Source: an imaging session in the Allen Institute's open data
# Somatostatin-labelled cells that burst at a grey screen and fall silent for strong gratings

Somatostatin (Sst) interneurons of the visual cortex are known for liking large, strong patterns. In this mouse, a third of the labelled cells did just that. Nearly a quarter did the reverse. Most of these fired large bursts while the animal ran in front of an empty grey screen, and they stopped almost completely when a strong grating appeared. Had they kept their grey-screen pace, these 27 cells would have produced about 1,100 calcium events during one series of 109 strong gratings. They produced 12.

Almost all the silenced cells lay in the top 200 µm of cortex, mixed among ordinary ones. They were also more sensitive than their neighbours: a grating too faint to recruit most ordinary cells already changed their firing. Whether they are an unusual kind of Sst cell, or other neurons that picked up the label, is the main question this session leaves open.

## The circuit and the experiment

From other work, Sst cells collect excitation from many nearby pyramidal neurons and return inhibition, largely onto dendrites. Their pooling makes them respond best when a pattern is large and strong. They also inhibit, and are inhibited by, interneurons that express vasoactive intestinal peptide (VIP). With the same kind of gratings used here, Millman and colleagues (2020, eLife) found that layer 4 Sst cells preferred high contrast, whereas VIP cells preferred low contrast and were suppressed by high. In the upper layers, Bugeon and colleagues (2022, Nature) found that molecularly identified Sst cells, if they responded to gratings, were almost exclusively excited.

The animal here was a five-month-old male carrying the calcium sensor GCaMP6f in cells with a history of Sst expression. Eight planes of primary visual cortex, each 400 µm wide and at nominal depths of 61 to 297 µm, were imaged about 11 times a second for an hour. They held 114 distinct cell bodies, counting only once those visible in two planes.

The mouse had no task. It saw 1,120 trials, each two seconds long with a one-second grey pause after it. Gratings drifted in eight directions, and 26 trials were left blank. In one 14-minute block, slow gratings (one cycle per second) varied in contrast from 5% to 80%. In the next, contrast stayed at 80% and the drift rate varied from 1 to 15 cycles per second. Six minutes of plain grey followed, and then both blocks were repeated. The listed stimulus times were one second late; all times here follow the screen's own timing signals.

This mouse hardly ever stood still. It ran for 99% of the session, at a median of 46 cm/s, and covered about 1.7 km. Everything below therefore describes the cortex of a running animal.

## Two populations take turns

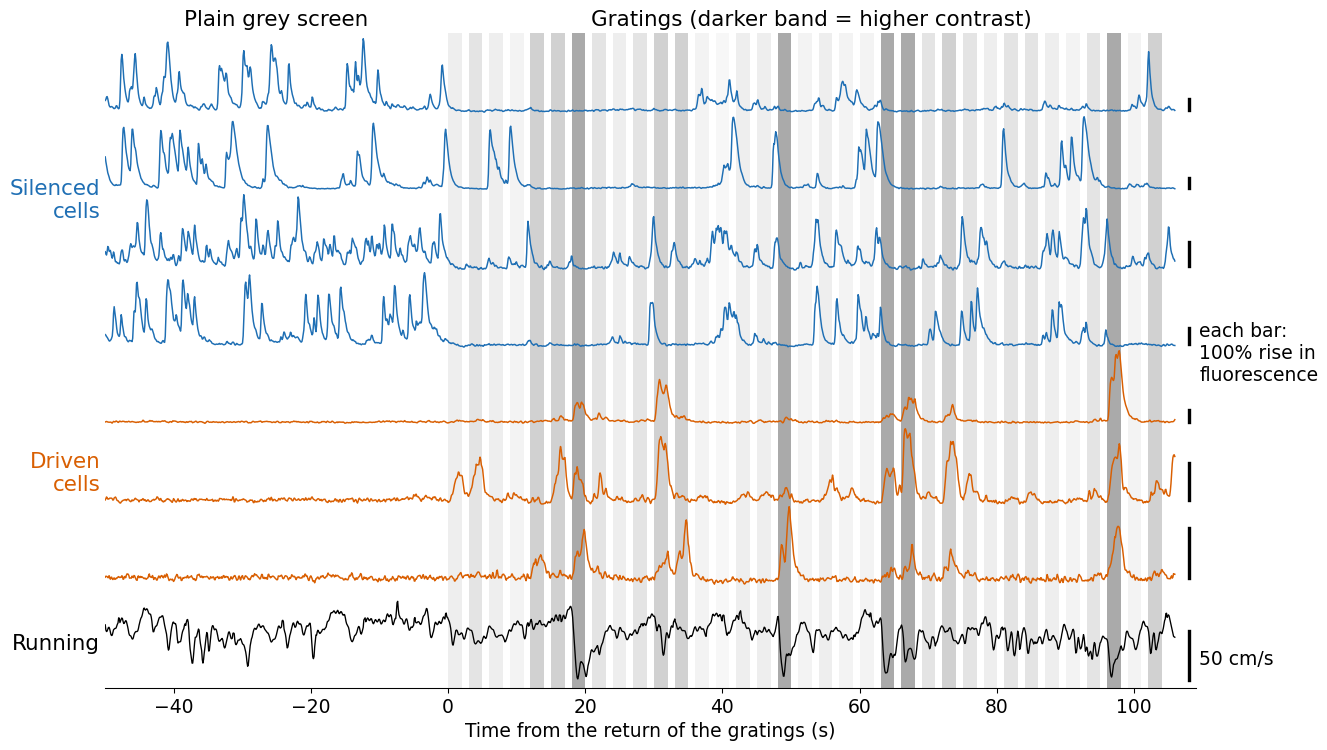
The figure shows seven clear examples as the long grey period ends and gratings return. Across the whole population, calcium events became more frequent with contrast in 37 cells (32%), here called driven, and less frequent in 27 (24%), here called silenced. An event is an abrupt rise in fluorescence of at least 30%, probably a burst of spikes. Of the other 50 cells, 36 gave fewer than 30 events in the hour, so little can be said about them.

During the six grey minutes the driven cells were nearly mute: 30 of the 37 had no event at all. The silenced cells averaged 12.6 events per minute. As a group they kept that pace from the first minute to the last, although single cells waxed and waned. In the 23 that were regularly active, a typical burst tripled the cell's brightness and lasted about half a second. Several lit up branching dendrites along with the cell body. The cells burst almost independently of one another, with a median pairwise correlation of 0.01, so no single shared pulse was triggering them.

Slow gratings at 80% contrast reversed the two roles. The driven cells rose to 12.7 events per minute. The silenced cells fell to 0.14, a drop of 99%, and 22 of them gave no event in any of the 109 presentations. Every direction of motion silenced them. Fast gratings did too, except in two cells that they excited.

The split held on fresh trials. All 19 cells identified as silenced from the first contrast block alone declined with contrast again half an hour later. Pairing the activity with the wrong trials identified no cell of either kind.

The driven cells fit the accepted mechanism, in which pooled pyramidal activity grows with contrast. The silenced cells seem to have a source of activity, synaptic or intrinsic, that needs no pattern, and a brake that nearly any grating applies. Running-related input could supply the excitation, but their average event rate on grey was about the same at 10–30 cm/s as above 50 cm/s.

## Silencing needs less contrast than drive

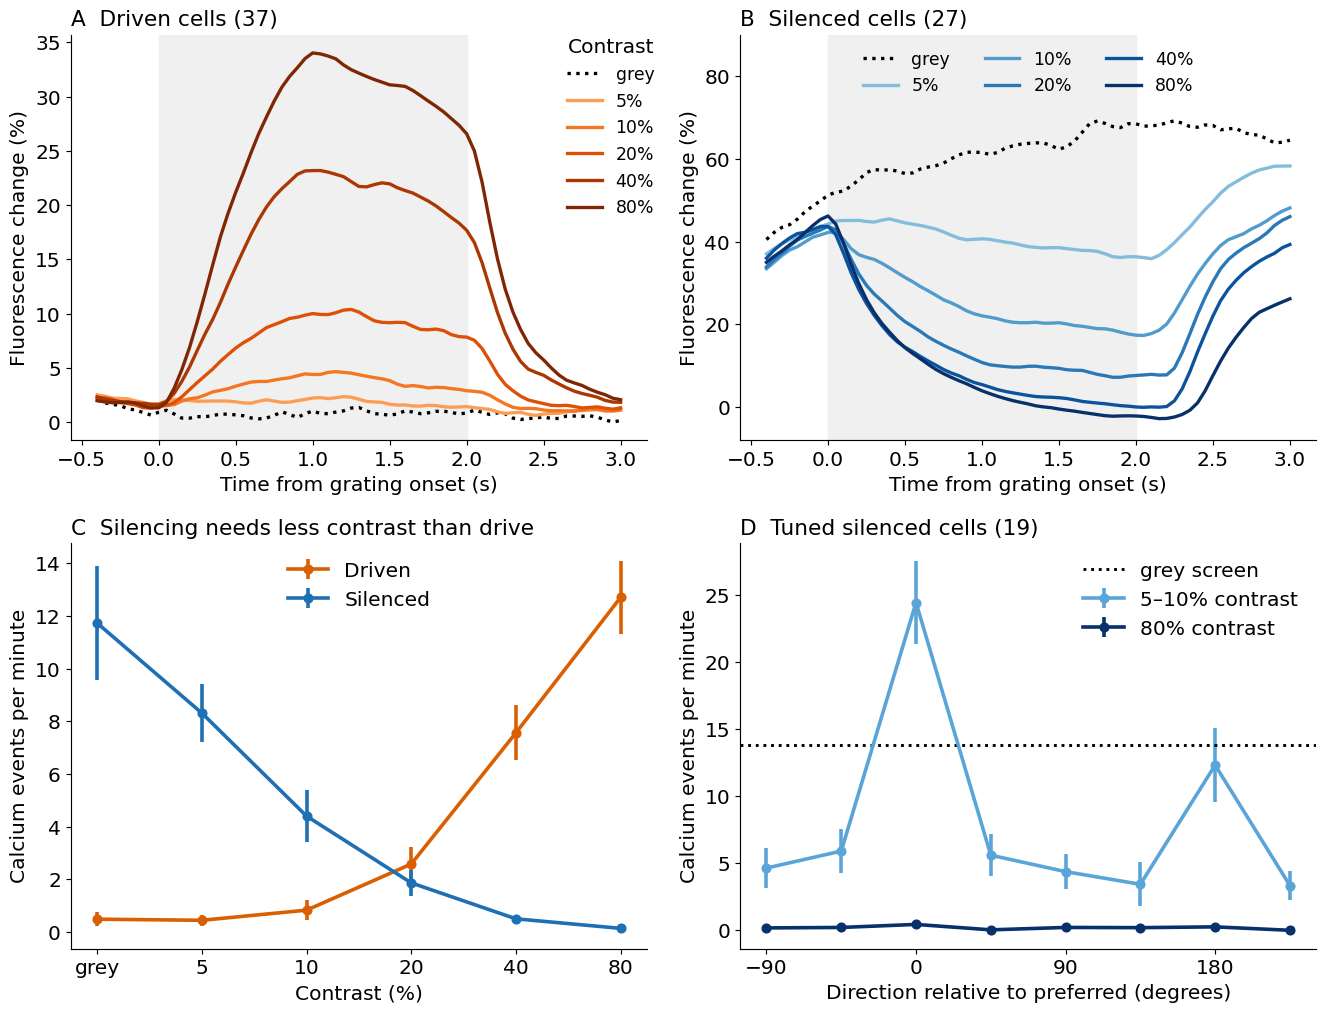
The two populations are not mirror images (panels A to C; shading marks the grating, and error bars show the standard error across cells). On blank trials the silenced cells gave 11.7 events per minute. That fell to 8.3 at 5% contrast, 4.4 at 10% and 1.9 at 20%. Suppression was half complete at about 8% contrast. The driven cells barely responded at 5% and needed about 35% to reach half of their largest response. At 10% contrast, suppression was already 63% complete while the driven cells had covered only 3% of their range in events, or 10% in average fluorescence. The sensor under-reports sparse spiking, so the gap in actual firing may be smaller.

Timing points the same way. After a strong slow grating appeared, the silenced population's fluorescence turned downward at 30–40 ms. The driven population began to rise at about 75 ms, and the median driven cell took 0.45 s to reach half its peak. These onsets are finer than one imaging frame and rest on some two hundred trials. The sensor may also be slow to report the first spikes of a resting cell, so the order is suggestive and no more. Driven cells at different depths showed no clear sequence among themselves.

The simplest wiring would have the driven cells inhibit the silenced ones. The evidence for it is weak. Across repeats of the same 10–20% grating, trials with brighter driven cells had fewer events in the silenced cells, but the correlation was only −0.19, and a shared input could produce it. The driven cells also appear too insensitive to start the suppression. Other candidates are fast inhibition from parvalbumin interneurons, which were not imaged, or the withdrawal of an input that itself dislikes contrast. The driven cells could then deepen the silence at high contrast.

## Faint gratings uncover sharp tuning

Averaging over directions hides something. At 5–10% contrast, 19 of the 27 silenced cells distinguished between directions (panel D above). With each cell's favourite chosen from half of the trials and measured on the other half, a faint grating in that direction evoked 24 events per minute. That is well above the 14 per minute these same cells gave on grey. Turning the grating by just 45 degrees cut the rate to about 6, below the grey level. The opposite direction, which has the same stripe orientation, gave 12.

At 80% contrast even the favourite direction evoked only about 0.5 events per minute. One cell was practically silent on grey, gave 46 events per minute to its favourite faint grating, and was silent again for strong ones.

About half of the tuned cells clearly exceeded their grey rate, and so act as detectors of faint, oriented patterns. In the rest, the favourite direction was mainly the one that suppressed least. A likely explanation is that the cells receive narrowly tuned excitation that saturates at low contrast, together with untuned inhibition that keeps growing. Near threshold the excitation can win for one orientation, and at high contrast the inhibition wins for all of them.

## The top 200 micrometres differ from what lies below

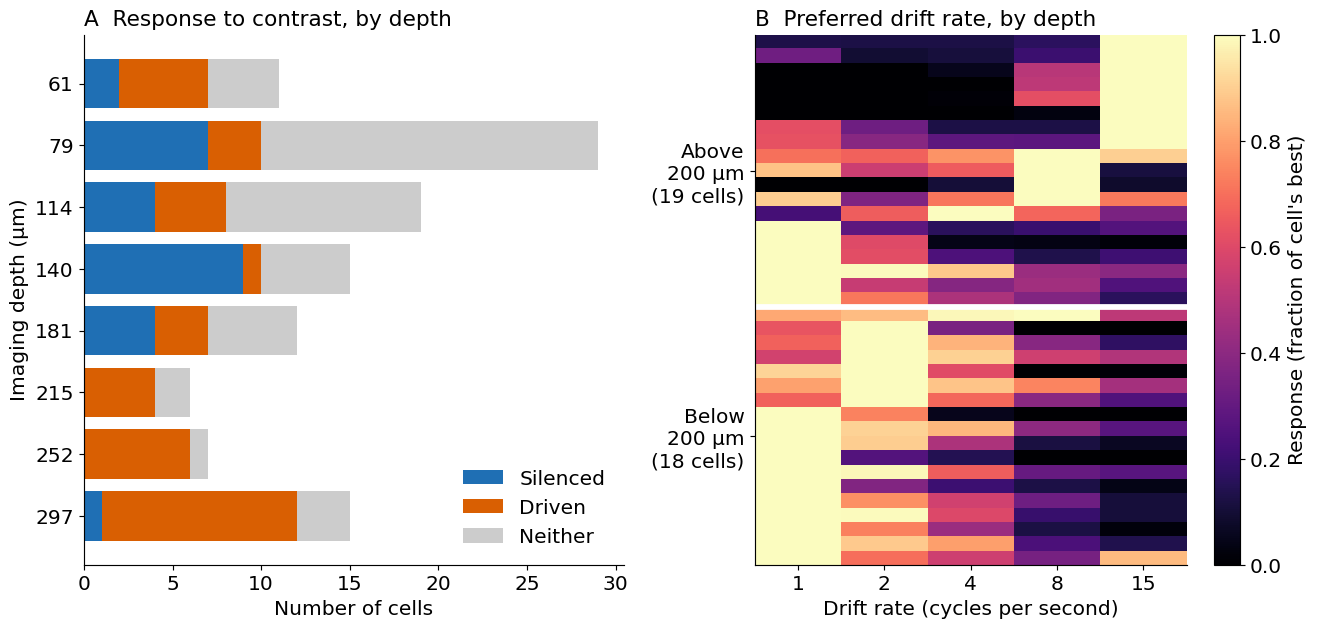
Below 200 µm the population looked as the literature predicts: 21 of 28 cells were driven and only one was silenced. Above 200 µm, silenced cells outnumbered driven ones, 26 to 16, among 86 cells (panel A). Within the upper planes the two kinds were intermingled. Dim cells are easier to miss at depth, but that does not readily explain the shortage of silenced cells there. They were about as bright at rest as their driven neighbours, and their largest transients were about three times bigger.

Speed preference changed with depth too (panel B, one row per cell). Thirty-seven cells, not all of them from the driven group, brightened by at least 10% for some drift rate. Of the 18 deeper ones, 17 preferred one or two cycles per second. Of the 19 upper ones, 12 preferred 8 or 15 cycles per second. Only about half of these 12 were driven cells, and two were the silenced cells that fast gratings excited. The division into fast and slow cells repeated between the two halves of the session in 33 of the 37.

All eight cells that preferred the very fastest grating, which sweeps across the screen at 375 degrees per second, lay at 140 µm or above. One ignored slow strong gratings entirely yet nearly tripled its brightness for the fastest. A test with slow gratings alone would have called it unresponsive.

Sst cells probably inherit such preferences from the excitatory cells they pool. If so, the upper cells sample a fast-motion channel that the deeper cells largely miss. A different mix of labelled cell types at different depths would be another explanation, and one column of cortex cannot separate the two.

## When the grating ends, a few cells rebound and the rest recover slowly

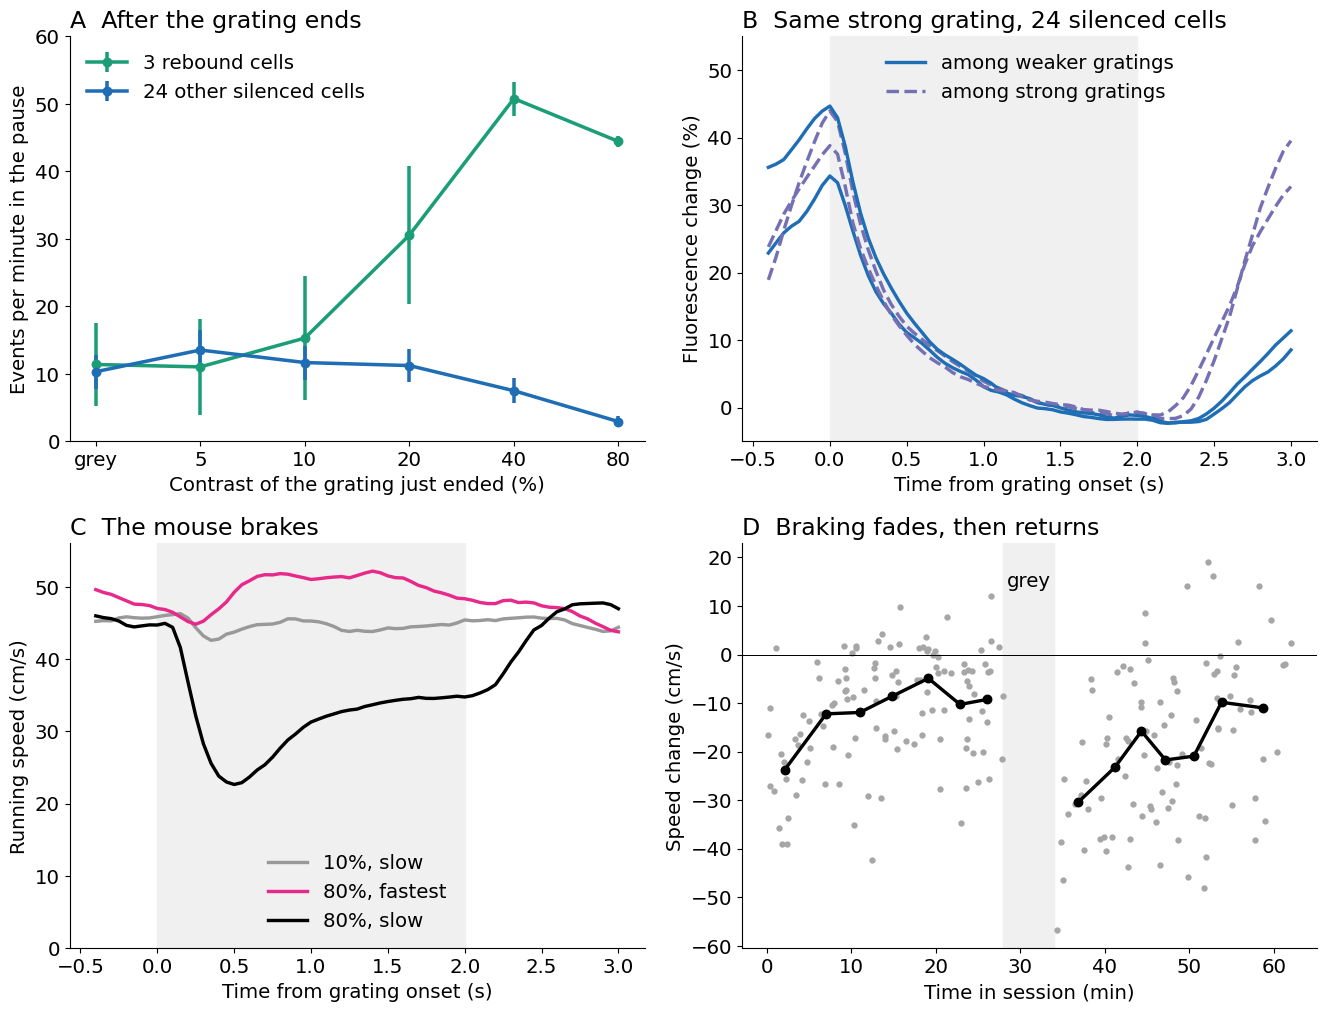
In the contrast blocks, the silenced cells divided again in the one-second pause (panel A). Three of them fired more after stronger gratings, rising from about 11 events per minute after a blank to about 48 after the two highest contrasts. Each fired after 50–84% of all strong gratings, and reached half its peak 0.3 to 0.4 s after the grating vanished. Two also burst regularly on grey. The third, the only deep silenced cell, gave fewer than one event per minute on prolonged grey, so its rebound marked the disappearance of the pattern. Release from inhibition is a plausible cause, although excitation from cells that respond to stimulus offset would look the same.

The other 24 cells, taken together, did the opposite. They resumed promptly after faint gratings, at 11 to 14 events per minute, but managed only about 3 after the strongest. Their suppression outlasted the stimulus that caused it.

## The lingering silence depends on what the mouse has been seeing

The slow 80% grating appeared in both kinds of block. In one it was an occasional strong stimulus among weaker ones. In the other, every grating was equally strong, though most drifted faster. It silenced the cells in both settings, but their recovery differed more than threefold (panel B, one line per block).

Across the four blocks in order, the 24 cells gave 2.4, 10.5, 3.5 and 10.2 events per minute in the pause after this identical grating. Recovery was poor whenever strong gratings were rare, and good whenever they were the rule. Nineteen cells followed this pattern and two went against it. The alternation rules out a steady drift in the recording, and the difference remained on trials in which the mouse slowed little.

The contrast of the single preceding grating made no detectable difference. Instead, recovery improved over the first minute or two of each all-strong block. Counting all drift rates, the cells gave about 3 events per minute in the first five pauses, 11 between the twentieth and fortieth, and 13 thereafter.

The driven cells showed no equally consistent change. Their response to the slow strong grating was unchanged between the first two blocks and fell only in the last. A reasonable guess is that a slow component of the inhibition onto the silenced cells adapts when it is used on every trial. Alternatively, the cells may grow more excitable when they are repeatedly held down. Either would preserve their firing in the gaps of a high-contrast world.

## The mouse brakes for slow, strong gratings

The gratings also changed behaviour, with no reward at stake (panels C and D). In the contrast blocks, an 80% grating cut running speed from 45 to 23 cm/s. Slowing began at about 0.15 s and was deepest at 0.5 s. Gratings of 40% contrast or less took off no more than 6 cm/s on average, and the fastest strong gratings caused no sustained slowing. Direction mattered as well: slow strong gratings moving horizontally took off 25 cm/s, and those moving vertically only 8.

Braking faded with exposure, from 26 cm/s over the first 15 slow strong gratings to 10 cm/s over the last 15 before the grey period. Afterwards it returned at 31 cm/s. It looks like an orienting or arrest reflex that habituates and recovers, although the change of block may contribute.

Running is known to alter Sst responses (Pakan and colleagues, 2016, eLife; Dipoppa and colleagues, 2018, Neuron), so braking was an obvious rival explanation for the silencing. It fails. The silencing began before the mouse slowed, and it was mostly complete at contrasts that barely affected speed. On 49 slow strong trials with little or no braking, the silenced cells still gave only 0.3 events per minute. The driven cells gave 11.9 on those trials and 11.4 when the mouse braked hard. Pupil and eye measurements were not available, so changes in arousal or gaze that leave running untouched remain untested.

## What is solid, and what these cells might be

One kind of apparent suppression here is probably not neural. After strong slow gratings, small bright specks in the tissue dimmed by about 5%, most deeply a little after the grating ended. Gratings are known to dim even activity-independent fluorescence, through changes in blood vessels (Yogesh and colleagues, 2025, eLife). Judged by average brightness alone, 45 cells would have counted as suppressed, and only a few of the extra ones look truly silenced. The count of 27 rests on the disappearance of large, abrupt events, which a slight dimming cannot cause.

Nor does the silencing come from the surrounding tissue. It was present in the uncorrected fluorescence of 26 of the 27 cells, and was typically at least 15 times larger than the change around them. The focus did seem to shift over the hour, since resting brightness changed by more than a fifth in about half the cells. That makes slow trends in response size unreliable, but it cannot create differences between randomly interleaved gratings.

The identity of the silenced cells is much less certain than their behaviour. Their taste for low contrast and their suppression by high contrast resemble VIP cells. But the VIP cells described by Millman and colleagues nearly all preferred one direction or its neighbours, whereas the favourites here were spread over seven of the eight, with about a third sharing the commonest. The same study found many upper-layer pyramidal cells that prefer low contrast. Sharp tuning with large bursts would suit such cells too, although strong gratings rarely pushed them below their grey-screen rate. This mouse line is known to label some non-Sst neurons, but the documented parvalbumin contamination is only 2–3% in the upper layers of visual cortex (Hu and colleagues, 2013, Frontiers in Neural Circuits). No molecular identification was available for these cells.

If they are Sst interneurons, then during running the upper cortex receives Sst inhibition from two sources in turn: one active when the scene is empty or faint, and one when it is strong. If they are not, a sizeable share of the upper-layer signal in this mouse belongs to another cell type. In either case, averaging all the labelled cells together would largely cancel two strong and opposite responses.

